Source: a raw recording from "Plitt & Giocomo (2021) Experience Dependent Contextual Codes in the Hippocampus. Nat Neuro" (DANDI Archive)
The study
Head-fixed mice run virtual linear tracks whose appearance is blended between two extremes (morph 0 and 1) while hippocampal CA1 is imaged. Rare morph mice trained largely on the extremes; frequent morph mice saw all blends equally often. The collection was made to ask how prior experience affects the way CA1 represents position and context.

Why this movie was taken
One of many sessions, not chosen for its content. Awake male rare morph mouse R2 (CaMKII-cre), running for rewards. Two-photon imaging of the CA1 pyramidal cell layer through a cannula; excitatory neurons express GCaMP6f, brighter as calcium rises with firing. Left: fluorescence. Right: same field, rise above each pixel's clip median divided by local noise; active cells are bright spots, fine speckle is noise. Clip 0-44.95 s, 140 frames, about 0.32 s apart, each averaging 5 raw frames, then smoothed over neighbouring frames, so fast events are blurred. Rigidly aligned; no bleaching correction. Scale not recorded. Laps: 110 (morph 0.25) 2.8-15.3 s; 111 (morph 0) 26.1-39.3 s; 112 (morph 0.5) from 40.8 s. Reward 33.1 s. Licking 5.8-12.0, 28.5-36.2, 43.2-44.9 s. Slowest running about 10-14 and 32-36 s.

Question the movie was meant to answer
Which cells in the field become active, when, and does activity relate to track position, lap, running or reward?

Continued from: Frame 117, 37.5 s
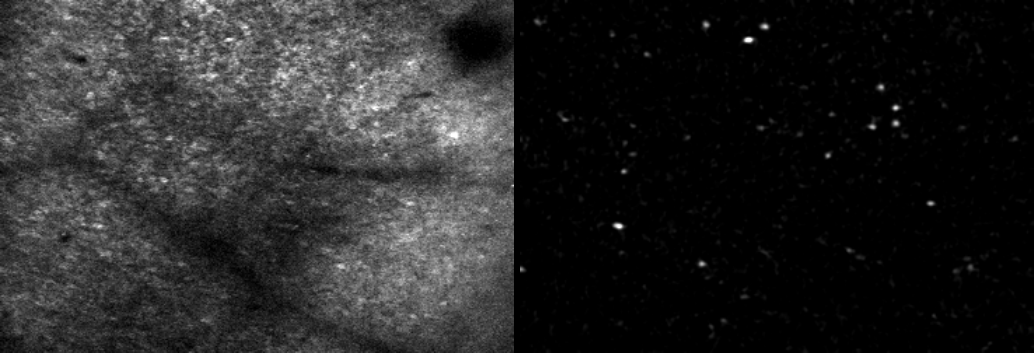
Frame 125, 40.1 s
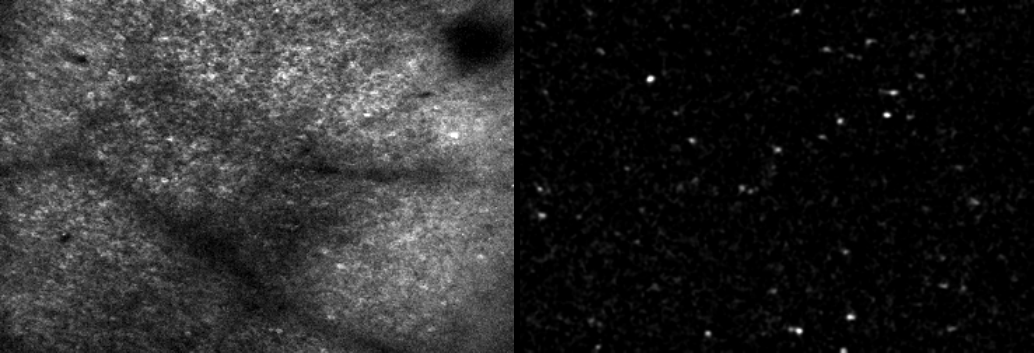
CA1 stays active after the mouse speeds up again, then replaces most of its late-lap set around the end of lap 111 (39.3 s). Some of the cluster near the void strengthens at 37.8 s while another member fades. By 38.5 s only one member is strong, so these cells do not share one event. A cell with a thin, faint trail is brightest at 38.5 s and weaker by 38.8 s; the trail could be a labelled process, but this is uncertain.

Several scattered cells hold at 38.8-39.1 s and are gone by 39.8 s, as expected if firing stopped near the lap end. One beside the void instead stays bright from 38.5 to 39.1 s, dims at 39.8 s and is faint by 40.1 s, so it probably fired repeatedly. New cells rise at 39.8-40.1 s, before lap 112.

Three of these cells had also fired around the end of lap 110: one peaks at 14.9 and 38.5 s, and then the cell beside the void (16.5 and 38.8 s) and a third, far from it (16.5 and 39.1 s). The order holds, but the steps are shorter here, when the mouse runs at about 72 cm/s rather than 25-45 cm/s. That fits distance covered better than elapsed time, with only three cells to judge by.

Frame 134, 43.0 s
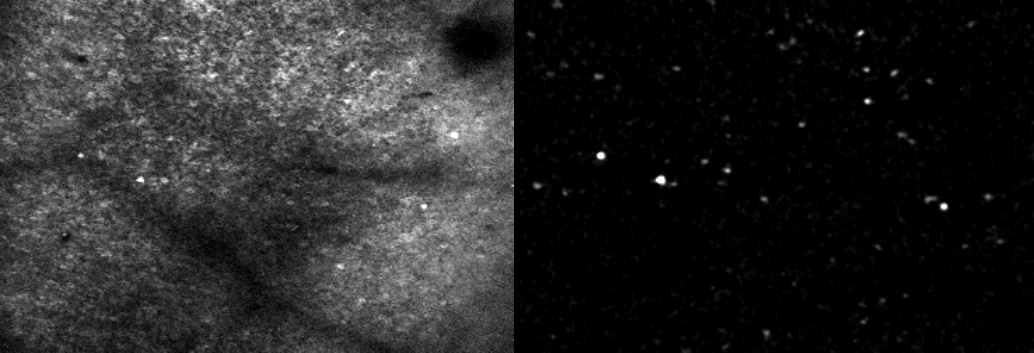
CA1 starts lap 112 (morph 0.5) with a weak, scattered group of largely different pyramidal cells, then builds activity through small, changing sets. Most of the 40.1 s set is fading by 40.7 s, just before the lap start (40.8 s), but about as many cells are active at 41.1 s as at the start of lap 110. What differs is which ones: of the three cells that peaked about 0.4 s into laps 110 and 111, one returns only weakly and two stay near their medians. The blended context could have remapped them, but one lap, begun after a much shorter gap than lap 111, cannot show this.

By 41.4 s three close neighbours on the side away from the void are active, but they peak and fade differently, so they probably receive partly separate drive. A cell with high resting fluorescence on the void's side is strong at 41.1-41.4 s, near the track start; on laps 110 and 111 it fired near 322 cm. It and most companions are weak or gone by 42.0 s.

Three widely separated cells then dominate. One rises first, very bright by 42.7 s; the others follow by 43.0 s, and all show in raw fluorescence, suggesting vigorous bursting. One is the long-active cell of laps 110 and 111, now on at about 150 cm, within its earlier stretch, so not every field has moved. It precedes licking (43.2 s), so licking did not start it.

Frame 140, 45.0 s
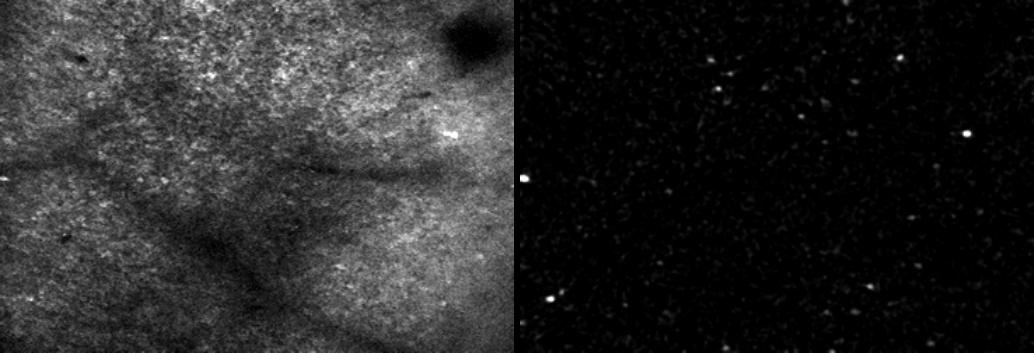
CA1 replaces all three dominant cells as licking begins on lap 112 (43.2 s), in overlapping steps. Two are still bright at 43.3 s and faint by 43.7 s; the third, the long-active cell of earlier laps, stays strong to 44.0 s before fading by 44.3-44.6 s. The staggered endings argue against one shared shut-off.

A cell on the void's side is bright at 43.3-44.0 s, then gone, while a neighbour outlasts it. Next, a cell at the far edge rises from faint at 44.0 s to strong at 44.3 s, joined by one beside the constantly bright cell near the void. Another far cell appears abruptly at 44.6 s. All three hold to 45.0 s, so motion during licking is an unlikely cause, although the edge cell could have shifted partly into view.

Position, licking or anticipation fits this relay. Across the clip, CA1 activity is sparse and sequential both on and off the track, but the laps are not interchangeable: laps 110 and 111 share cells firing at matching positions, the gap between them mostly does not, and lap 112 so far shares little beyond its long-active cell. This favours place coding on the first two laps; remapping on the third remains a possibility resting on one unfinished lap.

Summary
CA1 pyramidal cells fire sparsely, probably because interneurons hold most of them in check. In other work, CA3 and entorhinal input drives selected cells at particular places. Here GCaMP6f reports recent firing, probably mostly bursts, and activity passes through small, scattered, overlapping groups. During lap 110, cells take turns from 2.9 s, one stays active from 4.5 to about 7.4 s, and recruitment widens at 9.4 s before thinning by 13.3 s. Between laps, CA1 falls nearly silent at 21.0 s and rebounds at 22.0 s. Lap 111 opens (26.2-26.5 s) with several of the cells that opened lap 110, repeats part of its order, and brings back the long-active cell (27.2-29.4 s). Activity passes on through reward (33.1 s), fades to near silence at 35.6 s and returns by 36.5 s. Lap 112 starts with largely different cells; the long-active cell is then one of three that dominate at 43.0 s before being replaced by 45.0 s.

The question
The movie answers this in part. Activity relates to the track: of 23 cells clearly active on both laps 110 and 111, 13 peaked within 35 cm of the same position, against about 5 expected by chance, and the stretch between laps matched neither lap. Cells also recur just before lap starts (1.3 and 24.3 s; 2.6 and 25.9 s) and around lap ends (14.9-16.5 and 38.5-39.1 s). This favours place coding, though the mouse ran both laps at similar pace, so elapsed time is not fully excluded. Lap 112 (morph 0.5) matched neither earlier lap better than chance up to about 300 cm, apart from cells such as the long-active one. That fits remapping but is one unfinished lap. The number of active cells did not follow speed: CA1 was busy at 33 s during the slowest running and nearly silent at 21.0 s during fast running. Three cells active just before reward fired at the same place on unrewarded lap 110, so delivery does not explain them; the single reward brought no lasting, broad response.

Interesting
First, one cell fires over much the same stretch of track on all three laps (4.2-7.4, 27.2-29.4 and 42.7-44.0 s), while another moves from about 322 cm on laps 110 and 111 to near the start on lap 112. So stable and shifted fields may coexist. I am confident of the timing, less so that context is the cause. Many laps of each morph would test this.

Second, adjacent cells often differ: the long-active cell's neighbour joins strongly only on lap 110, and one of a close pair fires without the other at 2.6 s but with it at 25.9 s. That agrees with the lack of local clustering of place fields in freely moving mice (PMC12933062). Local competition through inhibition is a guess; pairwise correlations against distance, then interneuron silencing, would test it.

Third, CA1 keeps changing its active cells between laps (17.5-23.6 s), mostly with no counterpart elsewhere in the clip, yet repeats some in the run-up to a lap. The middle of the gap could be internally generated activity or a place visited only once here. Unsmoothed imaging over many gaps with local field potential, checked for sharp-wave ripples, would help.

